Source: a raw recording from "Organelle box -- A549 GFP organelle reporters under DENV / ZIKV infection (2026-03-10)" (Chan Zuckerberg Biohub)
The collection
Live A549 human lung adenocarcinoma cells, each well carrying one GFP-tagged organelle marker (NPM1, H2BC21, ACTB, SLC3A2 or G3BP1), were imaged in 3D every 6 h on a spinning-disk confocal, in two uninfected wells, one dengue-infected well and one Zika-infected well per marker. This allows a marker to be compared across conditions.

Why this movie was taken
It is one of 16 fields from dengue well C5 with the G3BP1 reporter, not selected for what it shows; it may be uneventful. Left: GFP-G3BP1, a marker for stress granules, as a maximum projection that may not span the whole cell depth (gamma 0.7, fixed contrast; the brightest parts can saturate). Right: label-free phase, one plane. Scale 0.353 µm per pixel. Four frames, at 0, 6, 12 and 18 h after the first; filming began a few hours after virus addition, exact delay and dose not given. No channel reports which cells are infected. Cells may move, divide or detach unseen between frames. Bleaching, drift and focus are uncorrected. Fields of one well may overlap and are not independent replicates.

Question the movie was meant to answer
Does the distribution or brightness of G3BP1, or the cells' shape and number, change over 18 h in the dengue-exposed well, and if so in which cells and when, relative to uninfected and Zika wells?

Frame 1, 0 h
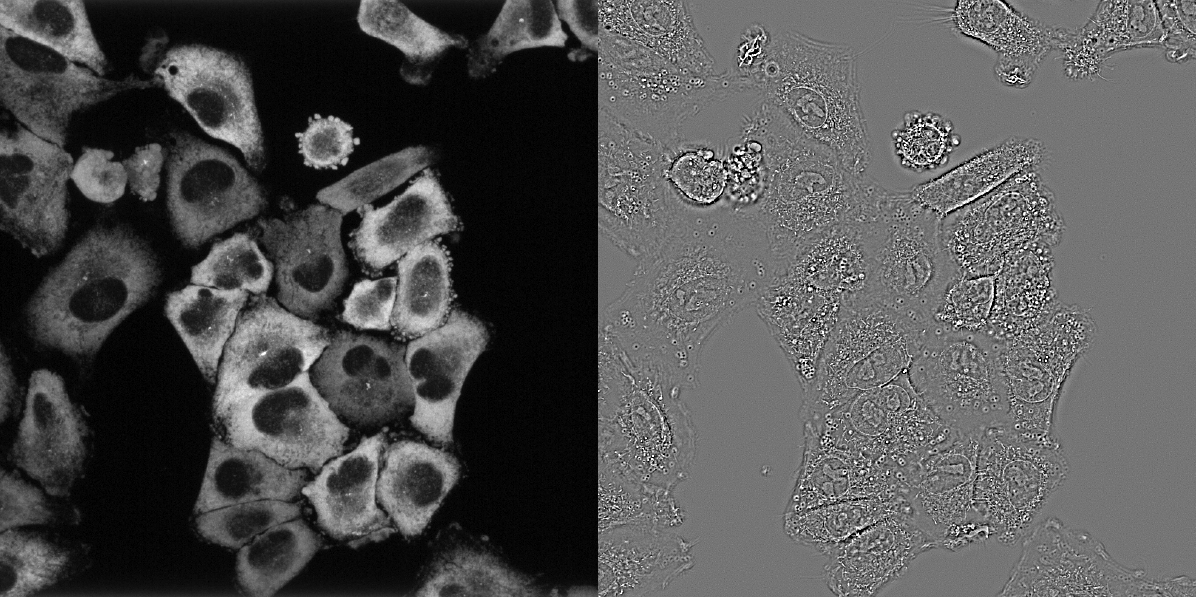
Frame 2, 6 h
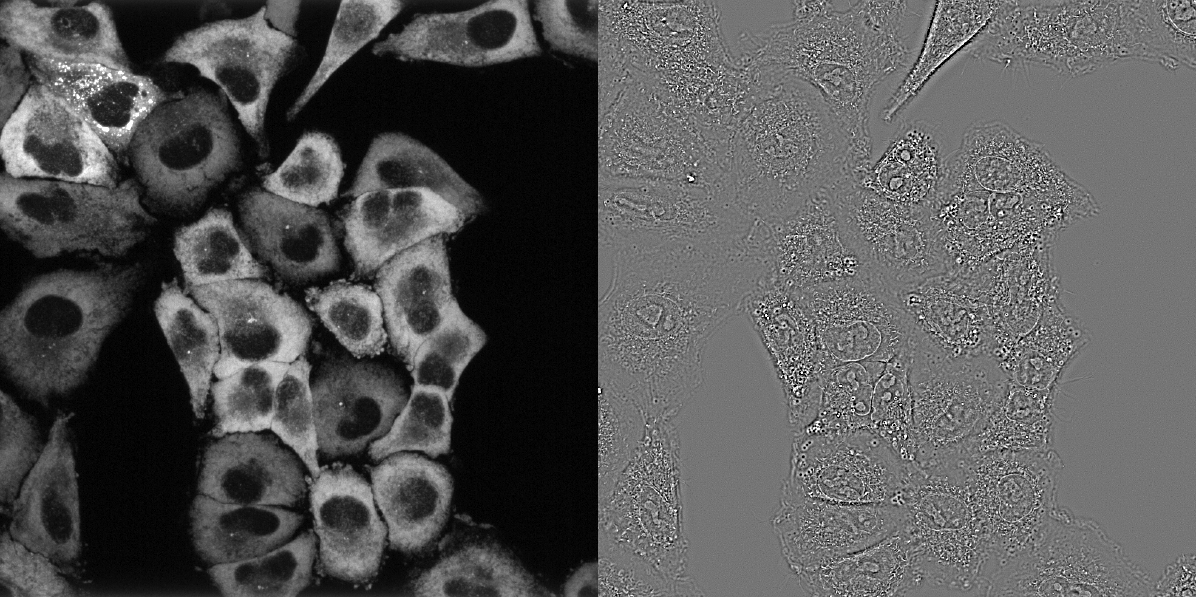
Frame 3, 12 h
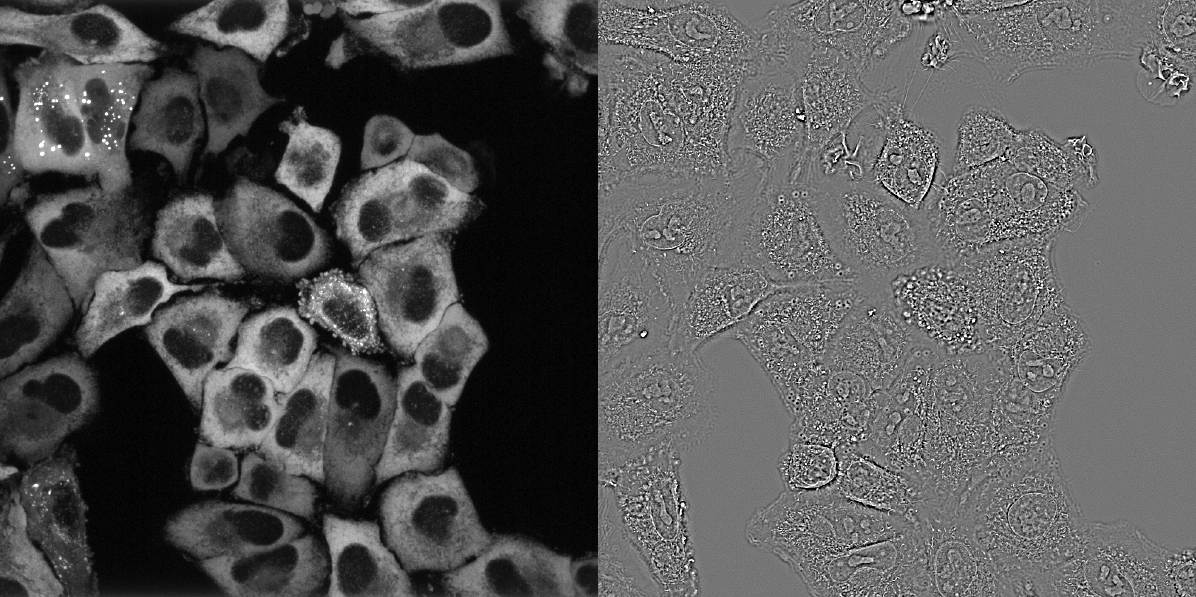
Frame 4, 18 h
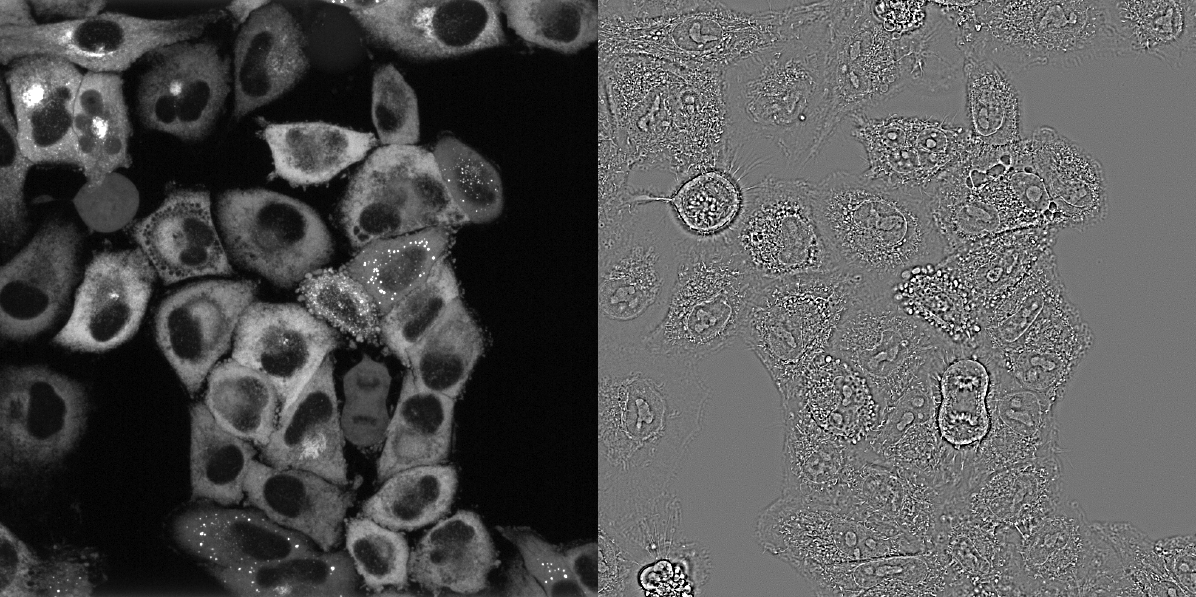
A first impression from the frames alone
Juxtanuclear clusters appear in cells with no scattered granules at the previous time point. Seen: several cells that were smooth at 12 h have a compact or lacy juxtanuclear G3BP1 patch at 18 h. One is a dim cell whose compact cluster sits in the notch between two nuclear lobes. Inference: there may be two routes, scattered granules that later gather and direct assembly at one perinuclear site. The second would fit recruitment to a viral replication compartment better than a classical stress granule response. A brief granule stage between frames would also explain it.

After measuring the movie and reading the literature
Stress-granule protein gathers beside nucleus in dengue-exposed cells
In one dengue-exposed field, three of three named cells whose stress-granule protein G3BP1 looked evenly spread at 12 h had a bright patch of it beside the nucleus at 18 h, but images six hours apart cannot show whether scattered granules came first.

Two routes to a juxtanuclear G3BP1 patch cannot be distinguished here. That would need imaging every few minutes with dsRNA and ER markers; none exists in this dataset, and blind per-cell scoring was not done.

What is seen is a change in where G3BP1 sits. By eye, 3 of 3 named cells are without scattered granules at 12 h and have a compact or lacy patch beside the nucleus at 18 h. At a fixed threshold all three have 0 foci at 12 h, while the neighbouring pair has 45, so the measure finds granules when they are there. The dim cell's cluster is clear-cut (3.66 times cytoplasm, 21 um2), but its identity is uncertain: two similar dim cells are present at 12 h. The top-edge and lower-central cells are better matched, but their numbers are weak. The top cell's box ratio falls from 2.55 to 2.40, bright area falls in both, a relative threshold finds 8 and 6 foci at 12 h, and both boxes had foci at 6 h. A blind detector flags only the dim cell of the three.

Elsewhere, DENV_10 has one clear and one probable smooth-then-cluster cell by eye, though their boxes held 2 and 7 foci at 12 h. In DENV_6 a measured cell goes from 50 to 26 to 15 foci as its patch brightens. The Zika field has scattered foci with central clumps. Neither of two uninfected fields has a large or lacy cluster, although small juxtanuclear spots occur there. Focus density at 18 h is 60 to 66 in three dengue fields, 90 in Zika and 15 and 25 in uninfected fields, but one uninfected field began at 51. There is one well per virus.

A maximum projection that may not span the cell could hide out-of-range granules at 12 h, or stack separate ones into an apparent cluster. The sharp, local texture makes projection unlikely as the whole explanation. Gamma was undone; the three named patches are unsaturated.

The mechanism is untested. Recruitment to the perinuclear replication compartment is my best reading, about 55%. The nearest paper I opened, PMC10754076, shows such compartments forming by convergence of scattered ER clusters, which favours a missed granule stage rather than direct assembly. PMC6613768 already places G3BP1 with Zika dsRNA. I withdraw the argument from residual foci: 5 in the top cell and 4 in one DENV_10 cell overlap the pair's roughly 6 per cell. A separate direct route is about 20% likely.

What remains new is small: live same-cell snapshots of G3BP1 in a dengue well, with six-hour gaps. Xia 2015, cited in a check but not opened, may already show it.

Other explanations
1. Missed scattered stage between frames (about 65% as the explanation of the apparent two routes). For: main pair 45 to 12 foci; DENV_6 cell 50, 26, 15 foci as its patch brightens; foci in boxes (b) and (c) at 6 h; published convergence of small clusters. Against: 0 foci above 0.2 at 12 h in 3 of 3 named cells, which one frame cannot make decisive.
2. Classical stress granules, or inclusions, that gather near the nucleus without any tie to replication (about 25%). For: no viral label; dengue-induced G3BP1 granules in lung epithelial cells are in print (Xia 2015, seen only as a citation). Against: some patches are lacy.
3. Enlargement of a normal juxtanuclear (centrosome- or Golgi-side) G3BP1 spot (about 15%). For: small juxtanuclear spots in uninfected cells and in the main movie at 0 h. Against: none seen became a large or lacy patch in uninfected wells.
4. Projection or thickness (about 10% for single patches; higher for apparent absence of foci at 12 h). Against: sharp texture in spread cells.
5. Mis-tracking: serious for (a), about 25%; about 5% for (b) and (c).
6. Well effect: one dengue and one Zika well, so not excluded.
(Rivals overlap; percentages do not sum to 100.)

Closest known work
Nearest, opened in passages: PMC10754076. Live SIM of Zika-infected cells shows ER clusters arising at several sites, merging and converging into perinuclear main replication compartments, from about 16 hpi; dengue also replicates in perinuclear compartments. Same: site and scattered-to-central order. Differs: ER marker, no G3BP passage found, live data mainly Zika.
PMC6613768 (opened): in fixed Huh7 cells G3BP1 colocalises with Zika dsRNA and cofractionates with replication complexes. Differs: Zika, no order of events.
PMC4081823 (passages): G3BP1 colocalises with dengue-2 RNA in HuH-7 cells, including puncta. Fixed cells.
PMC11962251 (passages): review citing delayed granule induction by dengue (Xia 2015, G3BP1 granules in human lung epithelial cells). Xia 2015 not opened, not found; it could already contain the pattern.
PMC9640912 (passages): perinuclear ER signal rises in live dengue-infected cells; no G3BP1.
PMC5225315 (passages): dengue and Zika suppress stress granules, which runs against the granules seen here.
Left as new: only live, same-cell snapshots of G3BP1 in a dengue well, with 6 h gaps.

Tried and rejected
Patch detectors also flagged whole bright cells and uninfected fields, so presence or absence of clusters rests on unblinded viewing. Strict detector at 18 h: main 3, DENV_10 5, DENV_6 3, Zika 1, uninfected 0 and 3: it does not separate the wells.
Whole-frame focus index per 1e5 cell pixels: at 0 h dengue 38.4, 36.3, 35.9, uninfected 20.0, 51.3, Zika 13.2; at 18 h dengue 64.7, 65.9, 60.2, uninfected 15.1, 24.8, Zika 90.1. The 18 h separation is clear, but one uninfected field starts above every dengue field.
My earlier argument that smooth-then-cluster cells keep almost no residual foci is withdrawn: (b) has 5 and the DENV_10 probable cell 4, against about 6 per cell in the pair.
Checks gave no usable output. No complete per-cell census was made.

